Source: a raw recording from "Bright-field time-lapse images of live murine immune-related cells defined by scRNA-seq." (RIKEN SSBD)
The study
The depositors filmed single live mouse cells in bright field, then isolated each with an automated cell picker and profiled it by single-cell RNA sequencing, which gave its type. One set covers three cell lines (T cell, leukemia, hematopoietic progenitor); the other covers primary CD4+ T, CD8+ T and B cells from blood.

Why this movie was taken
It is one of many recordings made to pair a cell's appearance over time with its sequenced type; it was not chosen for any event. It shows one cell assigned to the T cell line, apparently imaged in a mixture of the three lines (inferred from the file name). No treatment or control is recorded; medium, temperature and substrate are unknown. Greyscale transmitted light, 20x objective, one focal plane, no fluorescent marker; brightness is optical contrast and depends on focus. 30 frames, 1 min apart, 0 to 29 min. The field is a 32 x 32 µm crop, enlarged 4x to 0.08 µm per pixel, so fine detail is interpolated. The crop appears re-centred on the cell in each frame, so travel across the dish cannot be read. Contrast is fixed; no frames were dropped or averaged.

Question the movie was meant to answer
What do the outline, size and internal texture of this cell look like in bright field over 29 min, and do they change?

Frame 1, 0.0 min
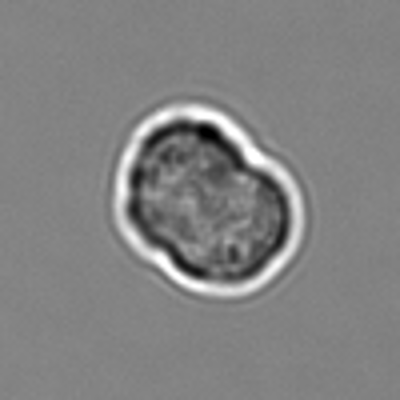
A single cell of a mouse T cell line is being filmed, a lymphoid cell that in culture typically grows in suspension and divides repeatedly. Its shape is set by the actomyosin cortex under the plasma membrane: even tension rounds the cell, while local contraction or weakening produces furrows, blebs or protrusions. A nucleus usually fills much of a lymphocyte's volume, with mitochondria and vesicles in the remaining cytoplasm. Nothing is labelled or knowingly perturbed, so the recording asks how outline, size and texture behave over 29 minutes before the cell's type is read from its RNA.

At the start the cell is large for a lymphocyte, roughly 15 µm long, as expected of a cycling line rather than a small resting T cell. Its cortex is drawn in at two opposed places, giving two broad, similar-sized lobes, yet no boundary crosses between them and the granular interior looks continuous. This could be early cytokinesis, with an actomyosin ring beginning to pinch the equator; no nuclear outline is distinct, but a single focal plane cannot show whether chromosomes have separated. A temporarily constricted interphase cell, or two closely pressed cells, would look similar. Progressive deepening of both notches would favour division. The sharp, unbroken edge suggests an intact membrane.

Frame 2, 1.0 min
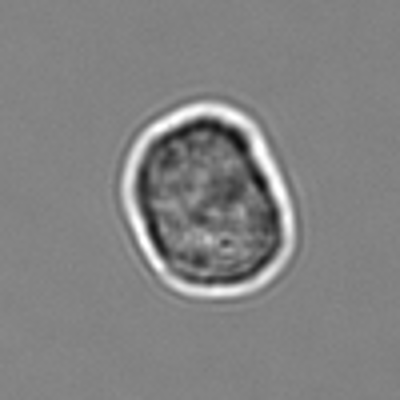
The cell has relaxed its waist within one minute. The notch on one flank is gone and the other has become a nearly straight, slightly dented side, leaving a blunt oval about 14 by 11 µm. A cytokinetic ring normally keeps tightening once it has indented the equator, so this reversal weakens the early-division reading. It also makes two pressed cells less likely, since the lobes merge smoothly with no boundary between them. More probably, an interphase cell held a transient cortical constriction: local myosin activity fell or spread out, and cortical tension with internal pressure pushed the flanks back out. Lymphoid cells can reshape their thin cortex this quickly.

The long axis also points in a new direction, so a loosely held cell may have rolled, hiding a furrow from view; only its reappearance would tell. The granules are rearranged, through either cytoplasmic movement or rotation through the focal plane. The edge remains continuous, with no sign of rupture.

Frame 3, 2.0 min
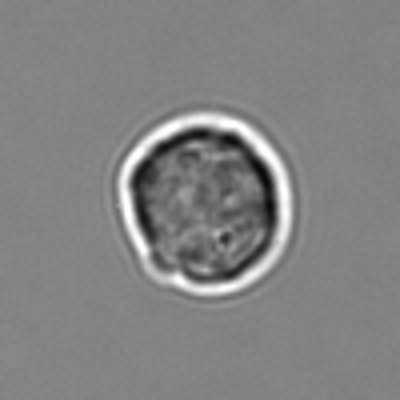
The cell keeps rounding up while a small patch of its surface pushes outward. The dented flank now curves outward and the body has shortened to a nearly round shape about 12 µm across, as expected if cortical tension has become more even. At one edge, a shallow bulge about 2 µm wide has appeared, set off from the body by a sharp nick. It is probably a bleb: where the cortex locally weakens or lets go of the membrane, internal pressure drives fluid cytoplasm out, often within seconds in other cells. A small actin-driven protrusion could look similar, and whether the bulge retracts will help tell.

A dark granule and a neighbouring dark patch have stayed in nearly the same places, so most of this change is genuine reshaping rather than rolling. No equatorial furrow has returned, which further weakens the division reading. One small bleb in a sharply bounded, still granular cell is no evidence of death.

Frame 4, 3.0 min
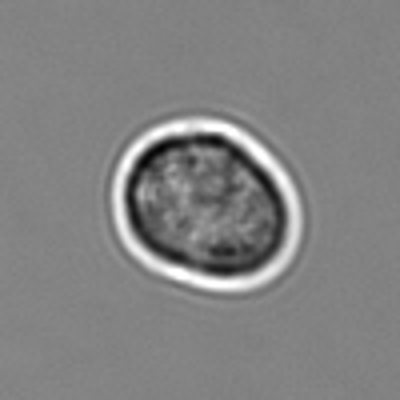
The cell has smoothed out the bulge and its nick within a minute, and has lengthened again. That lifetime fits a bleb: in other cells, expansion stops after 10–30 seconds, a new actin cortex forms under the detached membrane, and the bleb is pulled back over 1–2 min [PMC4632591]. A short-lived actin protrusion, or a bulge rolled out of the focal plane, could also vanish this fast.

The body is now a blunt oval about 13.5 by 11 µm, with little clear change in projected area, so the cell has mainly redistributed its contents. Two roughly opposed flanks have flattened, including the one that carried the nick, but neither is drawn inward. Cortical tension is probably stronger there, pushing cytoplasm toward the ends, so the rounding at 2 min was a passing state.

With no measurable indentation left on the outline, nothing now resembles a furrow. Dark granules lie close to the margin, but cannot be matched confidently to the earlier ones, so some rotation is possible. The edge remains sharp and unbroken.

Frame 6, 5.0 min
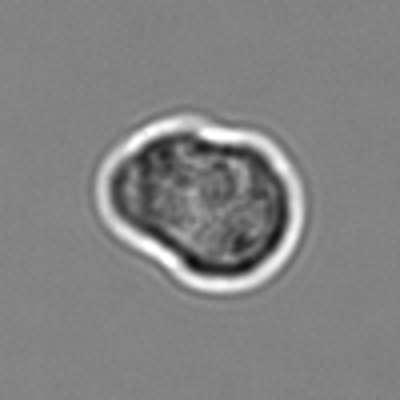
The cell is reshaping its cortex again, pushing out one end while drawing in its flanks. Most of the stretch came by 4 min, when the edge contrast weakened at both the leading end and a small bulging corner near the other end, probably softer or bleb-like cortex. By 5 min that corner has firmed up, while the leading end has become a broad lobe and the cell is about 14.5 µm long. One flattened flank has deepened into a concavity, and a sharper step has appeared on the opposite side. Probably myosin contraction at the flanks drives cytoplasm toward a softer stretch of cortex, although actin-driven protrusion could also extend the lobe.

The two indentations roughly face each other, making the clearest paired waist since 0 min. It lies nearer the protruding lobe and sets off unequal parts, which fits a neck behind a protrusion better than an equatorial ring, but only its release or deepening will tell. A rounded body about 3 µm wide has become clearer inside; if it is a nucleolus, which normally disassembles in mitosis, that would support interphase, but a vesicle could look similar. Dark granules near both ends stay roughly in place, favouring real deformation over rolling. The outline remains continuous.

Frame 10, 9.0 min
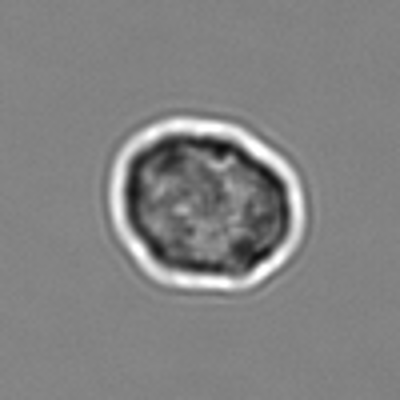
The cell has pulled in its protruding lobe and evened out its outline, so the stretching at 5 min was another passing deformation. It shortened by about 1 µm in the first minute, then regained part of that length. At 6 min each flank still carried a dent, but about 3 µm apart along the cell. One dent relaxed, while the other, on the flank that began to draw in at 4 min, tightened into a sharper notch at 7 min, relaxed at 8 min and was gone by 9 min. The cell is now a blunt, faintly angular oval about 14 by 11 µm. Myosin contraction probably lingered in that stretch of cortex for about four to five minutes, then spread or shifted, since short flattened facets now lie on other flanks.

The facing waist of 5 min therefore became one-sided and reversed, unlike a steadily closing cytokinetic ring, which further weakens the division reading. At 8 min two adjoining rounded bodies, each about 2–3 µm, stood out near the centre, then faded by 9 min. They could be nucleoli or vesicles, and drifting through focus or rotation would explain their fading. The cell keeps its intact edge and granular interior, with no clear net change in size.

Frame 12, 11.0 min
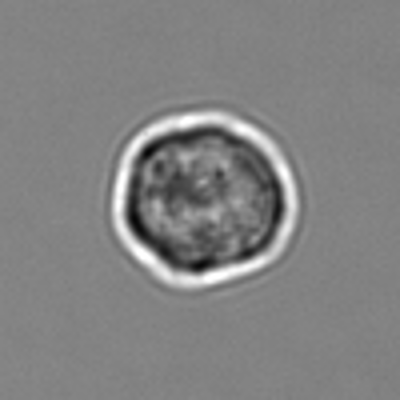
The cell keeps shifting where its cortex contracts and yields, while rounding up slightly overall. At 10 min one flank flattened and dented slightly between two blunt corners with weaker edge contrast. Actomyosin was probably pulling this flank in while softer cortex on either side bulged, though corners lying slightly out of focus would look similar. By 11 min the corners had been drawn in, leaving a faceted, nearly round body about 12.5 by 11.5 µm. Shallow flat stretches remain on several flanks, so tension is more balanced but still patchy.

A dark granule beside a bright spot stayed near the margin through 10 min; a similar pair lies 1–2 µm deeper at 11 min. If it is the same vesicle, cytoplasmic flow, motor transport or slight rolling could have moved it. A rounded grey region near the centre at 10 min gave way to an irregular dark patch, and neither identifies the nucleus. No paired furrow has returned, and the intact edge and similar size fit a live cell reshaping rather than dividing.

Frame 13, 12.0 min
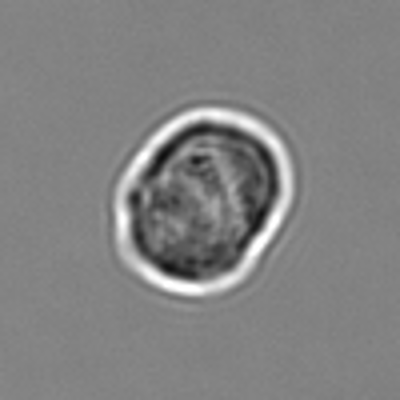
The cell has lost its brief near-roundness and lengthened again, to about 13 by 10.5 µm, by flattening two opposed flanks. One flank is nearly straight and the other dips slightly, so actomyosin tension has probably concentrated there and pushed cytoplasm toward the two rounded ends. Where the straight flank meets the next stretch of cortex, the dark inner rim is interrupted by a small nick with a dark spot beside it. This could be a local cortical weak point or small bulge, or a granule pressed against the membrane.

The interior has changed more than the outline: the central dark patch is gone, and a pale curved line now sweeps from one end along the denting flank. It might trace part of the nuclear margin, with cytoplasm as the darker crescent outside it, but a surface fold could look the same. Because few granules can be matched, the cell may also have rolled. The opposed flattening is too shallow to suggest cytokinesis unless it persists and deepens.

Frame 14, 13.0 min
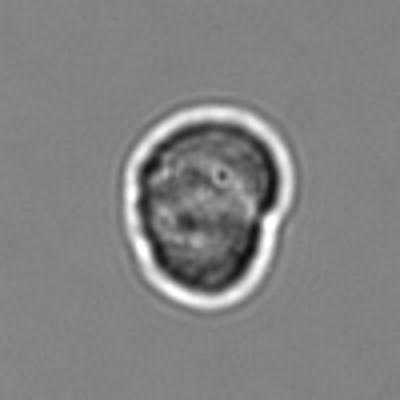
The cell has tightened its dipping flank into a sharp, one-sided notch, with the larger lobe overhanging it like a step. It has also lengthened slightly, to about 14 by 11 µm. Actomyosin has probably contracted strongly over a short stretch of cortex while the neighbouring cortex yielded and bulged. An out-of-focus fold or a broad bleb beside the notch could look similar. The opposite flank is only gently uneven, and its small nick has largely smoothed out, so this looks more like the asymmetric constriction at 7 min than an equatorial ring. A matching furrow that deepened and persisted would change that view.

The whole cell has also turned by roughly 30° in the plane: its long axis, interior texture and the marks on both flanks have shifted the same way by similar angles. The turn carries the dip of 12 min to the notch, so this is probably the same stretch of cortex contracting harder. Such turning suggests the cell is only loosely held.

Inside, a dark spot ringed by a pale rim, about 1.5 µm across, is probably a vesicle or granule in focus. The long pale curve seen at 12 min is reduced to a short streak running inward from the notch, so a nuclear margin remains unproven.

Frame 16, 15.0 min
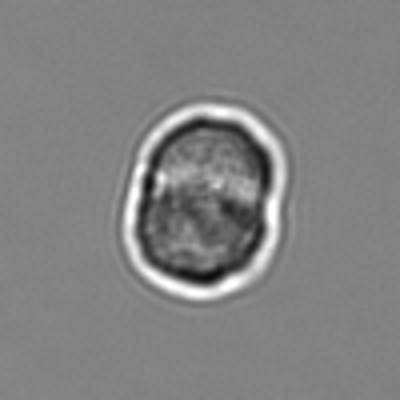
The cell has released its one-sided notch, stretched, then shortened into a blunt oval with a shallow waist. By 14 min the notched flank was nearly straight and the body tapered at both ends, about 14.5 µm long. Probably the local contraction let go while tension along the flanks pushed cytoplasm toward softer ends. By 15 min the ends are blunted, the body measures about 13 by 10.5 µm, and a broad dip sits near the earlier notch, with a small step at one end.

A pale band now crosses the cell roughly from this dip to the slightly indented opposite flank. It could be a constriction or surface fold in partial focus, or an organelle boundary. Cytokinesis is not excluded, but the previous notch opened again, so this waist must persist and deepen to support it.

A dark spot with a bright inner edge persists at that opposite margin from 13 to 15 min, probably a granule or small cortical fold. Its persistence argues against large rolls, although the interior pattern has changed.

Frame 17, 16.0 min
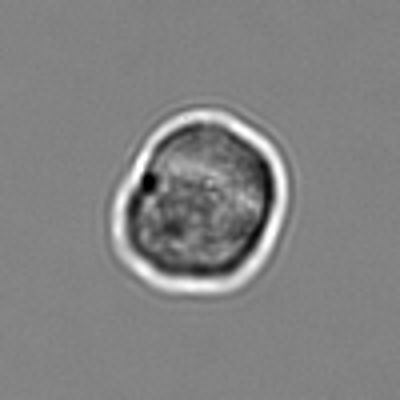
The cell has let go of its shallow waist and become somewhat rounder, about 13 by 11 µm, while one short stretch of cortex pulled in. The dipped flank now curves outward, so the waist has neither persisted nor deepened, which again counts against cytokinesis. On the opposite flank, a step-like indentation has formed and the cortex beside it bulges outward. Actomyosin tension has probably shifted there, moving cytoplasm into the softer neighbouring region.

The marginal dark spot now sits at the base of this indentation, and is blacker and rounder, about 1.3 µm across. That placement favours a tight surface crease over a granule, although a vesicle at the membrane coming into better focus would look similar.

The pale band is fainter and more broken. Since it weakens as the waist opens, it may have been partly a surface fold. A small bright spot near the centre stays roughly in place, arguing against a large roll.

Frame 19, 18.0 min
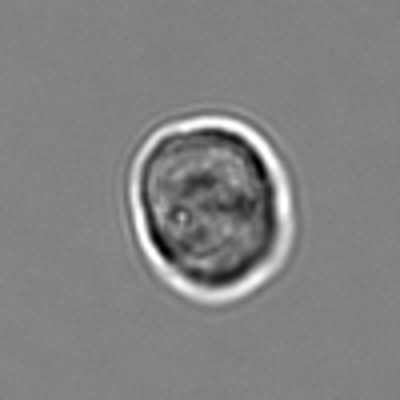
The cell has released the indentation from 16 min, rounded up and presented a smaller outline. At 17 min most of its outline was almost circular, and its projected area had fallen by about a tenth; by 18 min only about half to two-thirds of that was regained. The cell probably rounded up taller, or tipped so that its long axis pointed partly out of the plane. A focus shift could contribute, and a volume change cannot be judged from one plane.

At one end, a sharp notch and a fainter shoulder framed a broad bulge at 17 min, probably cortex yielding between two tighter stretches. By 18 min the notch had opened into a shallow flattening and the bulge had merged into a tapered end, as the flanks straightened and the body lengthened to about 13 by 10.5 µm. No paired furrow persists, so irregular cortical contractility still fits better than cytokinesis.

The black marginal spot vanished with its indentation, which strengthens the surface-crease reading, although a granule rolled out of focus could also disappear. A bright-centred ring, about 1.5–2 µm across, is now clear near one flank, where a dark curl lay at 17 min. It is probably a vesicle coming into focus. The central dark patches have rearranged, so partial rolling remains possible.

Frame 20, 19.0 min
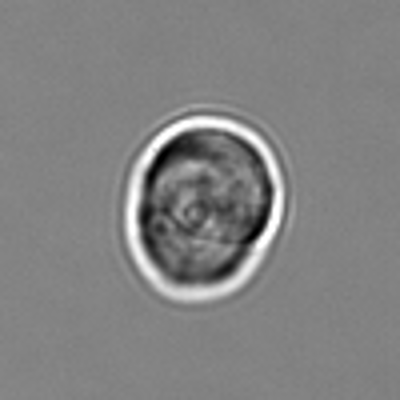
The cell is again a tapered oval of about 13 by 10.5 µm, but its long axis has swung by about 35°. Its projected area is still about a tenth below that of most earlier minutes, so the compact or tipped posture seen from 17 min continues. The corner on one flank has been drawn in, and that side now runs straighter toward a blunter end. The edge is also sharper than before, which would fit a taller, steeper-sided cell or a change of focus.

A thin dark line curves across the cell, meeting a break in the dark inner rim and setting off a smaller end region. It is probably the edge of a fold or shallow constriction above or below the focal plane, or the base of a broad bleb, where older cortex can remain as a seam in other cells. A nuclear margin is also possible. The outline shows no matching pair of furrows, so this line alone does not revive cytokinesis.

The bright-centred vesicle may have moved about 1.5 µm inward, where a duller ring lies. However, a dark-centred ring has appeared nearer the flank, and the same vesicle passing through focus could look like that. The interior texture matches poorly between these two minutes, so partial rolling is a real possibility.

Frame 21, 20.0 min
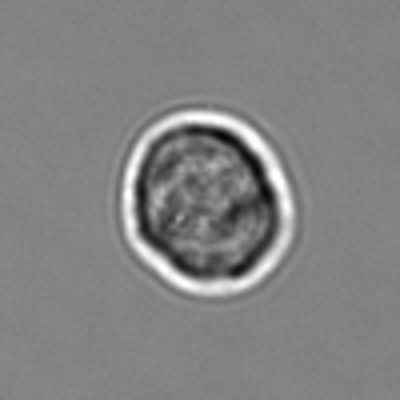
The cell has broadened to about 13 by 11.3 µm, regaining most of the projected area missing since 17 min. The flank drawn in at 19 min now swells into a blunt shoulder, while the opposite flank near the same end has flattened and dips slightly. Actomyosin tension may have eased on one side and risen on the other, pushing cytoplasm across the cell. Only one flank dips, so this is no better match to an equatorial ring than the earlier dents.

A change of posture explains the minute at least as well. Almost none of the interior texture of 19 min can be matched at 20 min at any in-plane angle, the poorest match of consecutive minutes so far, so the cell has probably tipped or rolled, or the focal plane has shifted.

The thin dark line is gone. A broader dark patch now runs inward beside the new shoulder, about 3 µm from where the line ended. A shallow surface fold that opened and re-formed, or a different part of the surface rolled into view, would explain this better than a lasting bleb seam. Both ring-like bodies have faded, leaving a small bright spot, so they were probably vesicles passing through focus.

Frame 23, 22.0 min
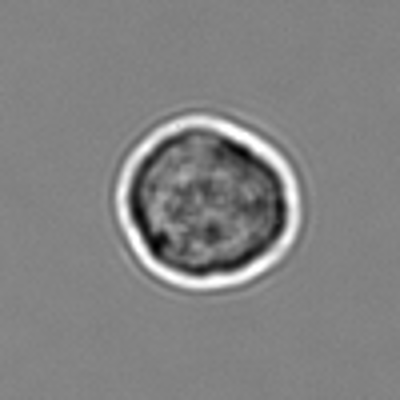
The cell has passed through a pear shape and returned to a nearly round, faceted body of about 12.5 by 11.5 µm. At 21 min the flank that dipped at 20 min had swollen outward, leaving one end broad and the other tapered between two straight flanks. Actomyosin tension probably rose along those flanks and pushed cytoplasm into the softer broad end. By 22 min the taper had blunted, one of its flanks had dented slightly, and a shallow dip had appeared at the broad end. These dents are not a matched pair, so shifting contractility still fits better than cytokinesis.

The dark patch beside the shoulder was gone by 21 min, consistent with a passing fold. A black spot about 1.3 µm across now sits against the membrane, but the cortex there is only flattened. A granule is therefore as plausible as a crease, so the crease reading from 16–18 min should not be extended to it. The inner texture has again rearranged, so partial rolling remains possible.

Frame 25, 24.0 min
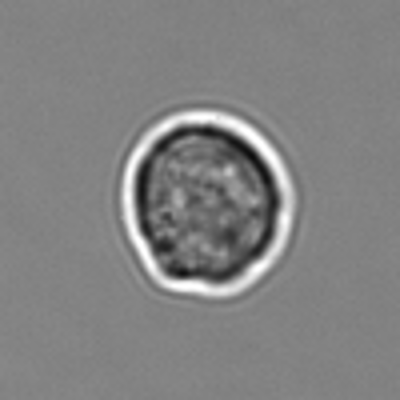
The cell has redirected its contractility, drawing out a slight elongation about 60° from the one at 22 min. At 23 min it was almost circular in proportion, with one flank flattened and a small nick in its dark inner rim. By 24 min it had become an oval of about 13 by 11.5 µm, with a smooth broad end and a narrower, angular end that carries a shallow dip between two blunt corners. Actomyosin tension is probably concentrated around the narrow end, while the rest of the cortex pulls more evenly. The dip has no partner across the cell, so cytokinesis gains no support.

The black marginal spot persists even though the cortex beside it bowed outward at 23 min and straightened again, and it now lies slightly inside the membrane. That favours a granule over a crease. A small ring-like body nearby, probably a vesicle, also stays nearly in place from 23 to 24 min, and the interior texture matches well without turning, so this last step was true deformation rather than a large roll. Faint arcs under the broad end run parallel to the edge and may be optical fringes, so they do not identify a nuclear margin.

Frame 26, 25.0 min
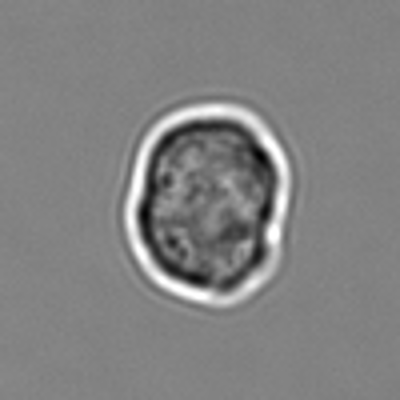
The cell has stretched along nearly its existing long axis, to about 13.5–14 by 11 µm, by pulling in both flanks. The dip at the narrow end has pushed out, while a small, sharp notch has formed on one flank and a shallower dip on the other. Actomyosin tension has probably moved from that end to the flanks, driving cytoplasm toward both ends. A tight crease could act as a small lens and explain the bright spot in the notch; a tiny bleb or particle there could look similar.

This is the nearest thing to paired indentations for several minutes, but they are unequal and offset by about 3 µm along the cell, so cytokinesis would need both to persist and deepen.

A smaller dark spot, now with a neighbour, lies near the earlier black marginal spot but clear of the membrane, which supports the granule reading if it is the same body. A dark patch inward of the notch also stays nearly in place, favouring deformation over a large roll.

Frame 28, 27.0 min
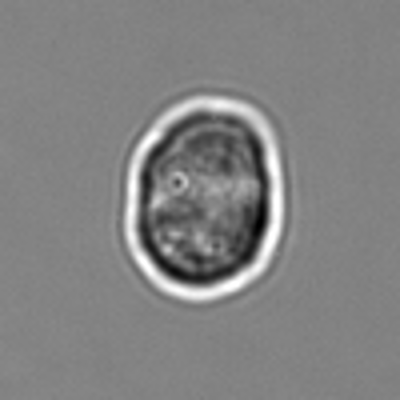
The cell has kept its stretched oval, about 14 by 10.5 µm, while again shifting its cortical contraction. By 26 min the sharp notch had opened and both flanks dipped shallowly near mid-cell, unequally and about 2 µm apart along the cell. This was a paired waist again, but shallower than the one at 5 min. By 27 min those flanks were straight or slightly convex, leaving only a small step nearer one end, which now tapers. A cytokinetic ring would be expected to keep tightening, so this release again favours actomyosin tension spreading along the flanks. A pale band still crosses mid-cell between darker halves; it could be a shallow fold out of focus or an organelle boundary, and is not evidence of separated chromosomes.

A dark spot near one flank at 25 min, partly ringed by 26 min, probably became the crisp dark-centred ring, about 1.5 µm across, at 27 min. It is likely a vesicle or granule coming into focus. It would have moved about 2 µm in the first minute and 1 µm in the second, so either it travelled within the cytoplasm or the cell turned a little. The surrounding texture has rearranged, so a modest roll cannot be excluded.

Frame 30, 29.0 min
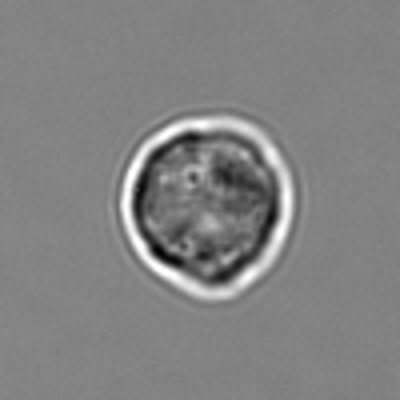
The cell briefly pushed out a bulge, then pulled it in and rounded up. At 28 min a blunt peak about 3 µm wide stood between two shoulders at one end. Its pale, granule-poor interior fits a bleb filled with fluid cytoplasm, though an actin protrusion is possible. Both flanks also had shallow nicks near mid-cell, offset by about 2 µm. By 29 min the bulge and nicks had gone, and the opposite end tapered between straightened flanks. The body now measures about 12.5 by 11.5 µm, and its projected area has fallen by about 9% from 28 min, when it equalled the starting area. Over the whole recording the cell covers more area when stretched and less when round, as expected if a fixed volume changes shape, so no volume loss need be inferred.

A dark-centred ring lies close to the vesicle's place at 27 min but was not clear at 28 min, so its identity is likely rather than certain.

Over 29 minutes, outline and texture changed almost every minute. Size showed no steady trend, but the outline was smallest at 17–19 min. No waist persisted, so the early division reading is not supported. The unbroken edge and reversible reshaping fit a live, contractile cell, although its nucleus was never identified.

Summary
The cell's shape depends on its actomyosin cortex, a thin contractile layer under the membrane. Where the cortex tightens, it probably squeezes cytoplasm toward softer stretches, so a dent on one side brings a lobe, taper or bulge elsewhere. At 0 min the cell was two-lobed with a paired waist, but the waist relaxed by 1 min. The cell then alternated between stretched and nearly round forms: elongated at 4–5, 7–8, 13–15 and 25–28 min, rounder at 2, 10–11, 17, 21–24 and 29 min. Sharp one-sided notches peaked at 7 and 13 min; the first flank stayed dented from 4 to 8 min, while the second opened within a minute. Brief bulges at 2 and 28 min, each gone a minute later, were probably blebs. Waists at 5, 15 and 26 min also released, so cytokinesis is not supported. The outline stayed continuous throughout. The nucleus, cortex and myosin were never directly seen, so this mechanism is inferred from shape.

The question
The movie answers it partly. The outline is sharp, unbroken and constantly remodelled: two-lobed at 0 min, a faceted oval at 9 min, shallowly waisted at 15 min, and nearly round at 17, 23 and 29 min. The cell measures about 12–15 by 10–12 µm. Its projected area shows no steady trend: it is about equally large at 0 and 28 min, and falls to roughly a tenth below average at 17 and 19 min before recovering by 20–21 min. That dip could be the cell rounding up taller or tipping on end, or a focus change; volume is unknown. Area tends to rise when the cell stretches and fall when it rounds, as expected for a fixed volume changing shape. The interior stays granular, but its spots, patches and bands rearrange almost every minute. Some of this is turning: the whole cell rotated about 30° in the plane between 12 and 13 min, and the texture could not be matched at all between 19 and 20 min, which suggests rolling or a focus shift. Texture change is therefore less secure than shape change. The frames cannot independently confirm the cell's type.

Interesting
1. Dents come and go on different flanks, most within one to three minutes, though one lasted about five. The long axis held nearly steady from 3 to 10 min and from 25 to 28 min, and swung in between. This could be pulsed RhoA–myosin activity, like the local contraction pulses described in adherent mammalian cells [PMC7710677], in a cell with only short-lived polarity; some of the swings are whole-cell turning. I am confident of the reshaping, moderately of the mechanism. Test: image tagged myosin light chain every few seconds, then inhibit ROCK or myosin II.

2. Waists appeared at 0, 5, 15 and 26 min, and a pale band crossed the cell at 15 and 26–27 min. The cell might constrict repeatedly beside a stiff nucleus, or random dents might align by chance. Confidence is low. Test: live DNA dye with z-stacks and a myosin marker, comparing waist positions with the nucleus over hours.

3. A black marginal spot lasted from 22 to 24 min while nearby cortex bowed and straightened, and a dark-centred ring was clear at 27 and again at 29 min. These could be lysosomes, lipid droplets or other vesicles. Confidence is moderate that they are internal bodies, low for type. Test: lysosome and neutral-lipid dyes with three-dimensional tracking.

